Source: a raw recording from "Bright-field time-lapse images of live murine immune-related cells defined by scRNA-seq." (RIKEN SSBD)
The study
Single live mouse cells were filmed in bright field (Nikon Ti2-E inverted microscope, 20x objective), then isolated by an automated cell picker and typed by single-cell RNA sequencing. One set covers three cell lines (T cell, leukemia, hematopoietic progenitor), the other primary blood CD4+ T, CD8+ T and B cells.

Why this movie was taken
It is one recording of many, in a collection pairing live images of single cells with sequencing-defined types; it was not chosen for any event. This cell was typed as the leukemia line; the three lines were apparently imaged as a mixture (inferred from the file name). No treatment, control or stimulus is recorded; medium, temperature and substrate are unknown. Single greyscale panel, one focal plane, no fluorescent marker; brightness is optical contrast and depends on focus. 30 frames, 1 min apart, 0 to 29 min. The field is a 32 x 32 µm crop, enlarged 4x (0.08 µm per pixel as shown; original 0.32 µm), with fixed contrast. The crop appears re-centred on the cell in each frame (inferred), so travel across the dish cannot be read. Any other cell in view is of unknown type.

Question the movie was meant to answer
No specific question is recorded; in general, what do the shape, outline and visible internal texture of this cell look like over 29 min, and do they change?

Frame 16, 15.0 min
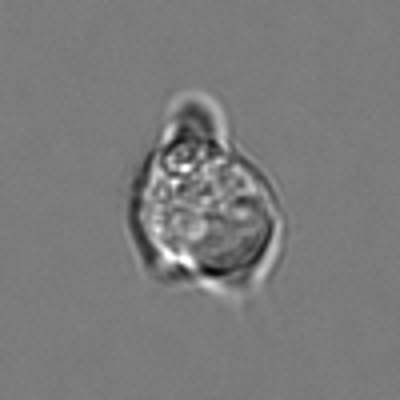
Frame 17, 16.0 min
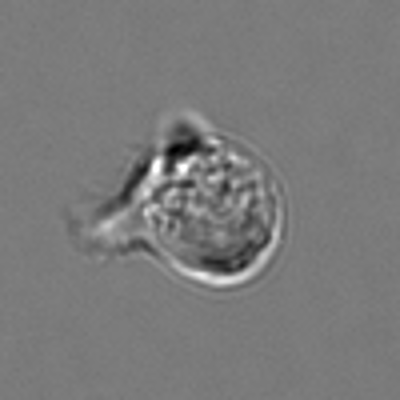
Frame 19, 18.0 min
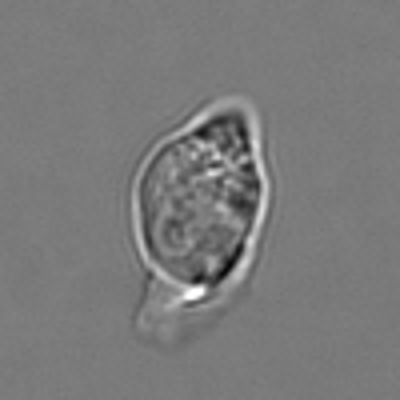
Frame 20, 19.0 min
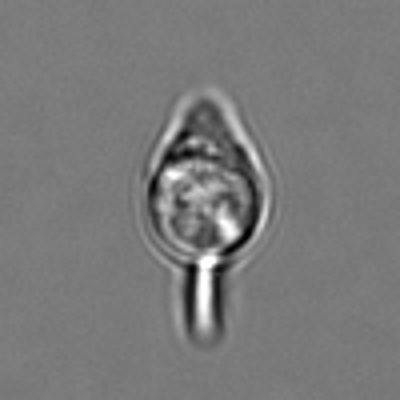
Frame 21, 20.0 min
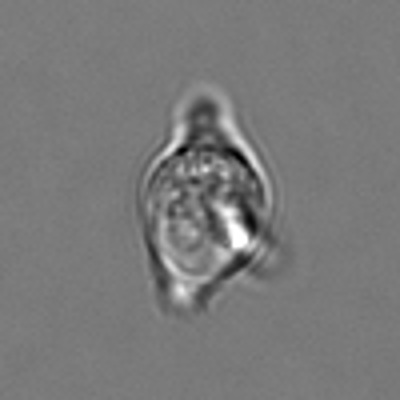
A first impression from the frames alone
Edge contrast reverses between folded fronts and the rear, and the 27 min arc has the front-type sign. Seen: the rear knob and most body edges are dark inside with a bright outer rim. The flank fold at 15-16 min, the rod at 19 min, parts of the front at 20 min and the long projection at 28 min show the reverse, a bright core or inner band bordered by dark. The arc at 27 min is also bright inside and dark outside. Established: in bright field, the sign of edge contrast depends on which side of focus the refracting edge lies. Inference: the folded fronts lift to a different height from the rear, and the 27 min arc may be a front sheet curled up and back over the cell. The notes read it as the rear end tipping up. If so, this leukemia cell repeatedly peels its leading edge off the substrate while the back keeps its level, and the 28 min projection is that sheet coming down again.

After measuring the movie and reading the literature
Leukemia cell seems to lift its front
In 7 of 30 frames part of a crawling leukemia cell, mostly at its front, shows the reversed edge contrast expected of something raised above focus while the tail usually does not, but no height was measured.

Two needed tests cannot be run: a z-stack for height and contact imaging for detachment. A third, run without using darkness to find the tail, supports the claim only partly.

A crawling white blood cell has a protruding front and a narrow tail, the uropod. Does reversed edge contrast here mean that the front leaves the dish?

The reversal is there. In 7 of 30 frames (15, 18-21, 27 and 28 min) sizeable parts of the cell become bright inside and dark outside; none this large occurs before 15 min, though a thin 8 min rod is faintly reversed. The hand-placed tail knob is dark inside in 29 of 29 frames, but it was recognised partly by its darkness. Chosen by outline shape alone, rear protrusions are dark-inside in 21 of 27 frames and front ones bright-inside in 12 of 21. So fronts are mixed and tails mostly one sign. The outline test agrees in six of the seven frames, four or five with normalised contrast; 18 min fails throughout.

Focus drift alone is excluded, because both signs share frames. Simulated objects denser than medium changed core contrast when focus crossed them, for all four sizes tried. With light from above, bright-inside means above focus. The light path is inferred and folded sheets were not simulated.

Two of three other leukemia cells repeat it; the third does not pass. The one T cell does not, and the one progenitor passes only in a single faint frame. One repeating cell, plate9_89, is reversed almost throughout and may partly reflect a different focus setting. In both repeating cells a dark granular disc lies inside the reversed outline and later emerges as the tail, as in a cell seen end-on on its tail. Two rounder comparison cells cannot make this leukemia-specific.

At 27 min the arc has the front-type sign and runs into a blurred thin tip outside the body, which slightly favours a front bent over the rear. But the knob is missing and the arc lies where it was, so a tipped-up rear remains possible. That the 28 min projection is this sheet coming down is not shown; it is still reversed.

The record reports nothing on this and no source paper was found. The nearest known result is Dictyostelium attached only by its tail with the rest in suspension; HL-60 cells also make free-standing sheets. What is new is an example in this mouse leukemia line. The practical lesson, an inference, is that edge sign partly reports posture, which image classifiers could mistake for texture.

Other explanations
1. Thickness or edge slope sets the sign: about 7%. Against: size did not set core sign in simulation; knob and 28 min projection have opposite signs. Irregular folded sheets were not simulated.
2. Whole-field focus drift as sole cause: under 2%, since both signs share frames. Focus offset between movies can, however, explain why plate9_89 is nearly all reversed until frame 26: its focal plane may simply be lower. About 35% for that movie; its dark disc and knob still differ from the body.
3. The whole body pivots upright on the tail, rather than a sheet peeling: about 35% as the main description here, and the better one for plate8_5. For: smallest area at 27 min. Against: the knob is beside the body in the other reversed frames.
4. 27 min only, rear tips up: about 30%. For: the arc lies where the knob was, granules lie beneath it, and by outline shape the rear protrusion was slightly positive in up to 5 of 27 frames. Against: the blurred thin tip at the arc's end.
5. Bright-inside means lower: about 5%. Debris in plate14_66, assumed settled, has the tail's sign.

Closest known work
Nearest: PMC3212573 (opened, passages): Dictyostelium cells are occasionally attached only at the tail while the rest moves freely in suspension, judged from the focal plane of the tail. Same: rear-anchored, free front. Differs: organism; no contrast-sign reading.
PMC5614560 (opened, passages): HL-60 cells on coated glass form free-standing sheets, some never touching the surface; it cites older work on ruffles peeling back from fibroblast and epithelial leading edges. Differs: human cells, chemoattractant, 3D fluorescence.
PMC2276041 (opened, passages): the uropod anchors T cells in collagen; no rearing on a flat dish in the passages read.
PMC10449835 (opened, passages): keratocyte lamellipodium thickness; a different effect.
PMC7010256, PMC9763939 (search summaries only).
Left as new: only the example in this mouse leukemia line.

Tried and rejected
Largest positive patch as a cross-movie score: rejected, it picks up halos and the plate5_14 vacuole; replaced by outermost-fringe sign. My first count of 3 of 3 other leukemia movies: withdrawn, plate14_66 stays at or below 0.24. Knob at 27 min: none visible. Height in micrometres: not attempted; index, aperture and original scaling unknown. Could the depositors' processing produce the effect? The single-plane images have fixed linear contrast and 4x bicubic enlargement; neither should reverse contrast in one part of a frame only. The backgrounds look flattened, and any such filter could strengthen dark/bright fringes but would act alike on tail and front (inference). No averaging or projection. Re-centred crops and 1 min gaps do prevent tracking the 27 to 28 min change.

